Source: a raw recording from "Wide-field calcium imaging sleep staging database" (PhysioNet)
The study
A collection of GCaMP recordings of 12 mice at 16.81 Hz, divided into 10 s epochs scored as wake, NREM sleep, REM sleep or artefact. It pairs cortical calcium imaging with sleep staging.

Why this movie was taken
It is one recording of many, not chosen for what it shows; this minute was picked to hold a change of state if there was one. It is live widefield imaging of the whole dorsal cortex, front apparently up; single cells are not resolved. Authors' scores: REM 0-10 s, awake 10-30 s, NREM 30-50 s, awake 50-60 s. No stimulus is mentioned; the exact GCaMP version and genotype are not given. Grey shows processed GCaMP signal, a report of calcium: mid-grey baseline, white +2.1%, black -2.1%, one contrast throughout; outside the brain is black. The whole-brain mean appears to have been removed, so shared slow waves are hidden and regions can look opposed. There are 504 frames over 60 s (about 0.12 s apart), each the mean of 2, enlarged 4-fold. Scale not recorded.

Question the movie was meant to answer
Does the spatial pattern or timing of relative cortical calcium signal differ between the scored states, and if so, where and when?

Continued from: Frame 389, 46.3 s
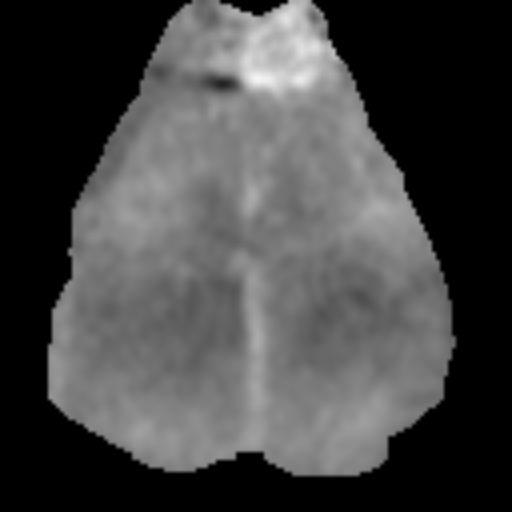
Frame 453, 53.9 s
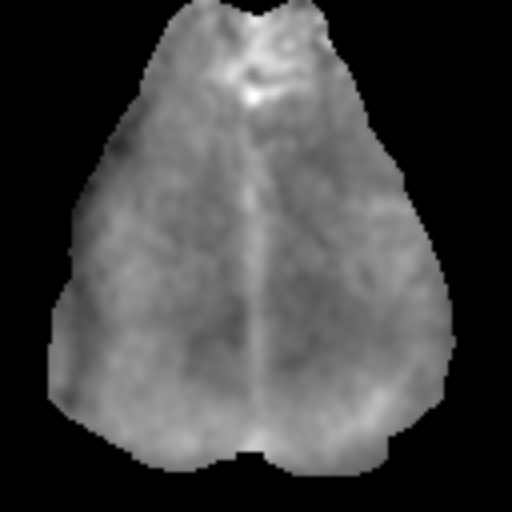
The cortex lets go of its somatosensory and parietal dip gradually around the scored NREM-to-wake boundary. The dip is already only about -0.5% on both sides at 47.6 s, half its depth at NREM onset. One hemisphere then reaches the mean by 49.5 s, before the scored awakening, while the other is still about -0.25% at 50.1 s. Arousal drive breaking up synchronised quiet periods would fit, but similar recoveries occurred within NREM, and 10 s scoring cannot time the awakening. A weaker, lopsided dip returns at 51.4 s.

By 53.9 s, the low signal sits closer to the midline, in medial-parietal, probably retrosplenial, and medial motor cortex, while lateral somatosensory and visual cortex rise on both sides. Whisker or body input on waking might raise the lateral areas, but no behaviour is shown.

The sagittal sinus stays bright at 50.1 s with little regional dip, so its brightness follows the dips less closely than I suggested. It peaks at 51.9 s with the lopsided dip, then dims by 53.3 s as dark parietal branches reappear in both hemispheres from 52.5 s. Those branches are now seen in scored wake, so my earlier link between their filling and NREM weakens. The venous confluence goes black at 47.6 s, stays partly dark into wake, then turns bright from about 52 s; with one lateral margin darkening, movement or blood probably contributes.

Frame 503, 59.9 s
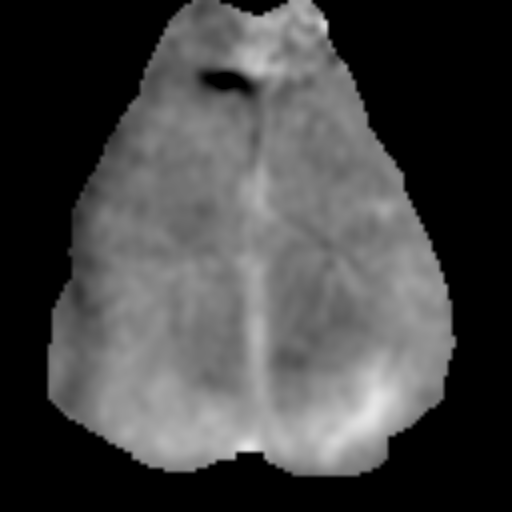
The awake cortex keeps its medial-parietal and probably retrosplenial territory low through 55.9 s, while lateral somatosensory and visual cortex stay relatively high on both sides. The lateral excess is lost in one hemisphere by about 57 s and in the other by about 58 s, so a brief sensory or arousal response is possible. From 58.1 s a broader dip spans parietal and motor cortex on both sides, with its parietal part deeper in one hemisphere, reaching about -0.55% near 58.5 s, and it mostly eases by 59.5 s. Visual cortex ends high on both sides, opposite to REM, but it was also low in early wake, so this does not cleanly separate states. The brightest, one-sided posterior streak probably includes a vein or bone edge.

The sagittal sinus darkens at 55.9 s with the parietal branches of both hemispheres, probably from venous filling, a hidden global calcium rise or movement. The venous confluence flips black, bright and black from 57.7 to 59.9 s. Its bright phase, near 58.5-58.9 s, falls within the broad dip and just after the sinus peaks, and it darkens as the cortex recovers. One movement, a blood change or a hidden calcium fall could therefore drive all three, and the broad dip cannot be read as purely neuronal.

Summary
The mouse dorsal cortex is a sheet of linked areas. Thalamic and callosal connections usually coordinate the hemispheres, while brainstem and basal forebrain modulators set state. GCaMP reports pooled calcium here, with the whole-brain mean removed.

In scored REM (0-10 s), regional balance stayed fairly steady, with visual cortex low on both sides from the start. Early wake kept that pattern until about 17 s, when lateral somatosensory cortex dipped and visual cortex recovered. Posterior cortex then jumped above frontal and motor cortex at 20.6 s, peaked near 1.2% at 21.2-21.4 s and collapsed at 21.9 s. Its steps of 0.1-0.3 s and suture-like edge point largely to brain movement. From about 25 s, still in scored wake, somatosensory and parietal cortex dipped on both sides, stepping down again at 28 s. The dip lasted through scored NREM (30-50 s), deepest at about -1% near 31-33.4 s and then slowly shallower. One hemisphere recovered briefly near 35.7 s and again by 49.5 s; the other rose gradually. Wake then brought low medial-parietal and raised lateral cortex at 53.9-55.9 s, ending with high visual cortex. Vessel or movement signals recurred along the midline.

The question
Partly. Relative calcium differed between the scored periods. Visual cortex was low in REM (about -0.4%), whereas somatosensory and parietal cortex averaged about -0.6% and visual cortex about +0.2% in NREM. Wake varied most. No pattern belonged to one state: low visual signal continued into early wake, and the paired dip began about 5 s before scored NREM. In another recording of this mouse, with REM then wake and no NREM, an equally deep dip in the same areas appeared in scored wake. NREM in two other mice showed no similar paired dip. The patterns also differ from other work, where visual and retrosplenial areas are relatively active in REM and somatosensory cortex in NREM (PMC9653484). No abrupt switch marked 10, 30 or 50 s. Somatosensory-parietal variation was mostly slower than 0.5 Hz, with little more at 1-4 Hz in NREM than in REM, but shared slow waves are removed with the mean. One REM epoch, 10 s scoring and blood or movement signals prevent a clear answer.

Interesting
1. Somatosensory and parietal cortex dipped about 5 s before scored NREM. Local sleep could begin early there, but a similar dip in this mouse's wake without NREM makes quiet wakefulness, a slow blood change or a changing optical baseline at least as likely. Confidence in a sleep-onset link is low. Recording EEG, EMG and pupil with finer scoring, and keeping the global signal, would test whether dips lead sleep onset across many transitions.

2. The sagittal sinus often brightened when this territory dipped and darkened at recovery, in wake as well as NREM (correlation about -0.7 after 22.5 s), though it stayed bright at 50.1 s with little dip. It may expose a hidden global calcium change, or venous volume or movement may alter both. Mean removal itself exaggerates the association: measured against nearby cortex it stayed clear in one hemisphere and weakened in the other. Confidence is moderate in the association, low in its cause. Haemoglobin reflectance imaging and a GFP control mouse, analysed with the mean retained, would separate these.

3. The venous confluence behind the olfactory bulbs flipped between bright and dark in wake and NREM. Fast flips at 13.6-15.9 s had no clear cortical partner, but later bright phases often came with lower motor and parietal signal (41.9, 44.8, 58.8 s), and in this mouse's other recording the confluence brightened with nearly every parietal dip. Breathing, posture or venous pressure could move blood or brain there and also colour the cortical map. Confidence is moderate that its source is not neuronal. Respiration, motion tracking and vessel-diameter imaging would test this.

